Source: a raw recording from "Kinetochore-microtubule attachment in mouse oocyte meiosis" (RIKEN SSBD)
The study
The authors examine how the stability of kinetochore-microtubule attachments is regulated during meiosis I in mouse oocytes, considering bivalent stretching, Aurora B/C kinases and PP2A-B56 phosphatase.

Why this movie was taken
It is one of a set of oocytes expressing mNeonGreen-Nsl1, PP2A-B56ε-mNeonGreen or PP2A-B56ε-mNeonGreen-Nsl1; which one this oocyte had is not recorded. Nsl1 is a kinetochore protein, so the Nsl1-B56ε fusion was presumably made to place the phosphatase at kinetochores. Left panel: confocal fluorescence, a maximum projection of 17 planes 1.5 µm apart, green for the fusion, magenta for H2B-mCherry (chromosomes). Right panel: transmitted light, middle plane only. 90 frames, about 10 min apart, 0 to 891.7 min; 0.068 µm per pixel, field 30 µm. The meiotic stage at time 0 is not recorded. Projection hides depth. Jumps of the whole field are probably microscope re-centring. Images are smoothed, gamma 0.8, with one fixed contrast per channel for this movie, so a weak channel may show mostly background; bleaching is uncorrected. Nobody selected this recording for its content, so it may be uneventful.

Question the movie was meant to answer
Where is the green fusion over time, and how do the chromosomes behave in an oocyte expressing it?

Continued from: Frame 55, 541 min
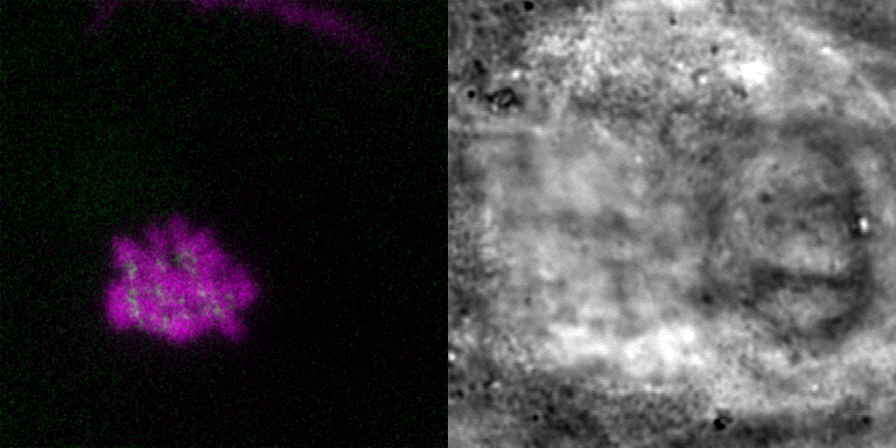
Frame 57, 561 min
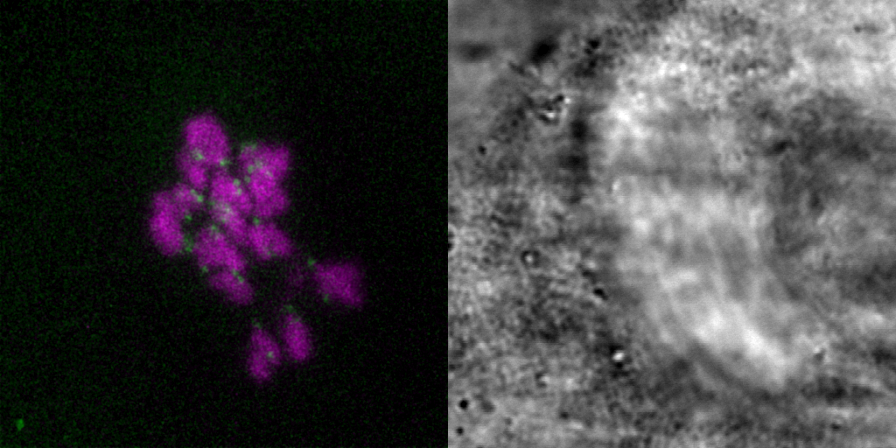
The oocyte is scattering its retained chromosomes, probably along a forming meiosis II spindle. The compact set lengthened along one axis from about 10 µm to 13-14 µm by 551 min and about 19 µm by 561 min. Three bodies, still touching or close to the main group at 551 min, are now separated from it by clear gaps, so turning in view alone no longer explains the spreading noted earlier.

Smooth cytoplasm with streaks running roughly along the same axis has become distinct, consistent with microtubule bundles, though these are unlabelled. The separated chromosomes keep their fusion dots mostly toward the main group, with arms pointing away. This suggests arms pushed outward while kinetochores are held toward the spindle, rather than kinetochore-led transport to a pole; depth could alter that reading.

Several bodies carry two close dots, fitting sister chromatids still joined. The fusion remains at kinetochores, and no metaphase II plate has formed.

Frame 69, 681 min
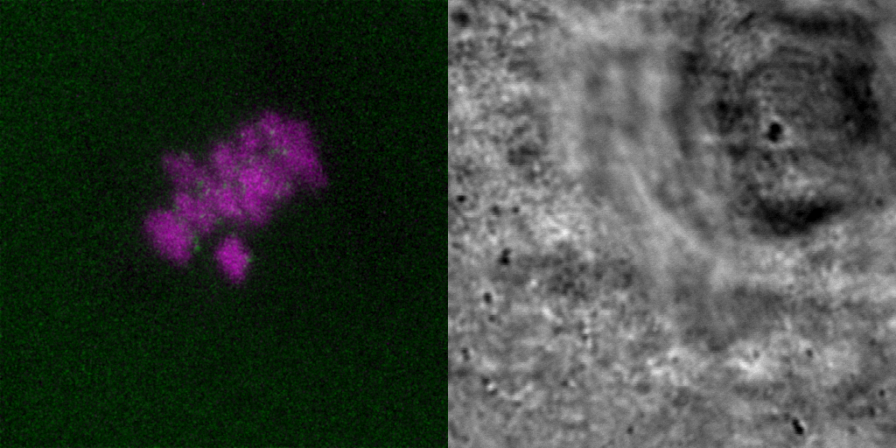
The oocyte has congressed its retained chromosomes into a rough metaphase II plate, tighter than any array it reached in meiosis I. Scattering peaked first: at 571 min several chromosomes lay on one side of the main group and one stood apart on the opposite side, about 19 µm from end to end, so they were being spread both ways. Between 571 and 581 min the set drew together to about 11 µm along the spindle axis, and by 601 min it was a band about 14 µm long and 6 µm thick, lying across the streaks in the clear cytoplasm. This fits an edge-on plate, although some streaks curving around the neighbouring droplet may be its out-of-focus fringes.

At 571 min a second H2B-mCherry mass with faint fusion dots entered the field edge, about 17 µm from the retained set. It is probably the other homologue set, which would support reductional segregation; it is cut off, so a closed polar body is not shown.

The band then persisted for 80 minutes without separating into two sets, compatible with the usual metaphase II arrest, in which Emi2 restrains APC/C. Alignment is incomplete and dynamic: one body stood clear of the plate at 601-611 min, lay against it by 631 and was detached again at 681, possibly the same chromosome leaving and returning.

The fusion remains in the plate, but its dots fade while diffuse signal rises across the field. Release into cytoplasm or continued translation could contribute, as could depth, bleaching or rising background.

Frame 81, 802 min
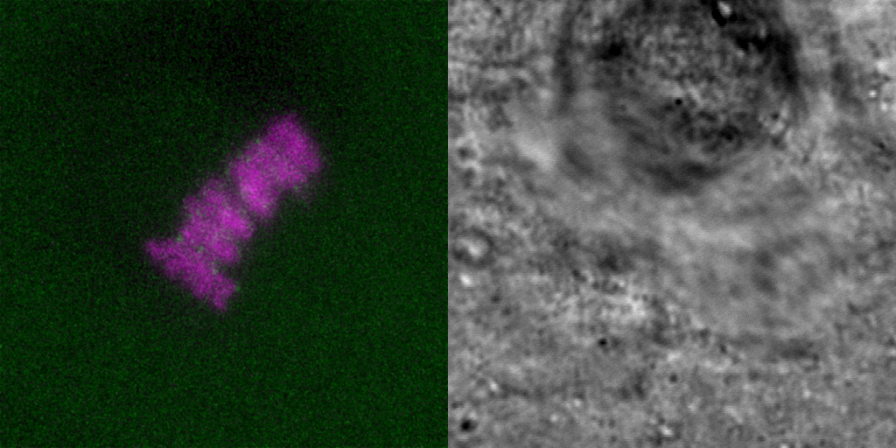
The oocyte is maintaining a metaphase II plate and correcting individual stragglers, compatible with metaphase II arrest. The off-plate chromosome noted earlier had closed in by 701 min and merged with the band by 721, so its attachments could still support congression. At 741-761 min elongated bodies, probably chromosome arms, projected from one face and then drew back. Another body stood off the opposite face at 781 min; by 802 the plate, about 14 µm long and 6 µm thick, had reabsorbed it. No second set separated.

After 741 min the plate swung by roughly 25° while the neighbouring round body moved the same way around it, suggesting that the oocyte or its spindle and surrounding cytoplasm turned together.

Fusion dots remain in the plate but are faint. A darker patch in the diffuse signal follows the round body, so some of that haze is probably real cytoplasmic fusion, displaced there. The body is most likely the droplet present from the start, now out of focus: it is about as wide, and in a sister oocyte a similar droplet already looked dark and granular soon after germinal vesicle breakdown, before any polar body could exist. Its lack of chromatin therefore says nothing about polar body formation.

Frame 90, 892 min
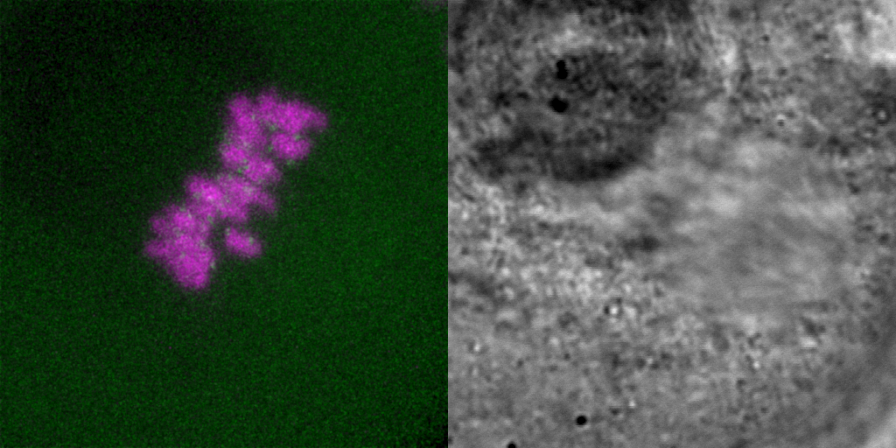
The oocyte is still holding its metaphase II plate at the end of the recording, compatible with arrest, but the plate stays loose. Chromosomes projected from one end at 822 and 842 min, separated by partial compaction at 832. By 862 min many bodies were individually resolved, some in apparent pairs with fusion dots between them, as expected for sister chromatids joined at centromeres with splayed arms. This was not anaphase II: by 892 min they remained one band, about 15 by 6-7 µm, with one small body off one face since 872, a persistent alignment fault.

The plate tilted by roughly 15° until 832 min, then swung back while the droplet kept moving aside, so the two no longer turn together as noted earlier.

Fusion dots remain at kinetochores and are clearer than at 802 min. The diffuse signal follows the cytoplasm, dropping over the droplet and beyond the apparent oocyte edge, which strengthens the case for a cytoplasmic pool. H2B-mCherry signal grazing the field edge between 822 and 882 min could be the other chromosome set seen at 571 min, but is cut off, so a closed polar body stays unconfirmed. Without a control oocyte, the poor alignment cannot be attributed to the fusion.

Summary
Meiosis I pairs homologues as bivalents, whose kinetochores must attach to opposite spindle poles before arm cohesion is cut. This oocyte began in prophase I, with the fusion at about nine probable centromere clusters. The fusion flooded the still-outlined nucleus at 40 min, the germinal vesicle broke down at 40-50 min, and chromatin condensed by 70 min. Bivalents then spread over what was probably a microtubule ball, kinetochores inward, and individualized by about 271 min. End-to-end stretching first became evident at 230-240 min, as expected when the spindle elongates [PMC12457643]. Congression narrowed the array from about 20 to 14 µm along the spindle by 291 min, then held it near 13 µm, with bivalents still moving in and out and the spindle axis rocking by 15-30°.

Homologues separated between 441 and 451 min without a tight plate having formed. One probable set packed together by 471 min, loosened from 501 min and scattered up to about 19 µm at 561-571 min. A second H2B-mCherry mass with faint fusion dots appeared at the field edge at 571 min, probably the other set. The retained set formed a rough metaphase II plate by 601 min that persisted to 892 min, compatible with arrest. Microtubules were unlabelled, and a closed polar body was not shown; the round body nearby is most likely the original droplet, not a polar body.

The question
The movie answers partly. The fusion's location is clear: centromere patches at 0 min, the whole nucleus briefly at 40 min, kinetochore dots throughout bivalent rearrangement and stretching (210 and 291 min), weak dots at 471 min, sharper ones at 531-541 min, then dots plus diffuse cytoplasmic signal at 892 min. This persistence suggests an Nsl1-containing construct, but does not prove which one.

Chromosome behaviour is also clear: stretching from 230-240 min, partial congression (291-441 min), anaphase I at about 451 min and a loose metaphase II plate with stragglers that leave and return. The movie cannot show whether the fusion caused any of this, or whether attachments were abnormally stable: construct, microtubules and a known control are all missing. Segregation accuracy is also unknown.

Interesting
1. The oocyte entered anaphase I with bivalents spread over about 13 µm. Sister oocytes of the set, their constructs also unrecorded, had late arrays of roughly 11-14 µm, so this looks usual here rather than a defect of this oocyte. Part of it is bivalent length, about 3-4 µm. A weak checkpoint response to a few misaligned chromosomes is reported in mouse oocytes [PMC3898714], but whether any attachments were faulty is unknown. Test: image Mad2 and securin alongside oocytes of known construct, then count chromosomes in metaphase II spreads.

2. The diffuse fusion signal was strong at 0 min, very low by 291-441 min, rising from 461 min and high again by 892 min, when it stopped at the apparent oocyte edge. The fall was slow before envelope breakdown and faster after it, which bleaching alone does not predict, and one sister oocyte repeated both fall and recovery while two others started with almost no signal and gained it. A cytoplasmic pool depleted after breakdown and later resynthesized would fit; the late rise is probably real, the mechanism is a guess. Test: quantify it against a free mNeonGreen control, with reduced exposure and translation or proteasome inhibitors.

3. The fusion filled the nucleus above the cytoplasmic level at 40 min, before the nuclear outline was lost, coated the chromatin, and was gone from it by 60 min. A sister oocyte did the same. It could mark import or retention just before breakdown, plus brief chromatin binding. That it happened is fairly sure; the cause is not. Test: image every minute with each construct, a nuclear-envelope marker and an inert nuclear-entry tracer, with and without Aurora inhibition.

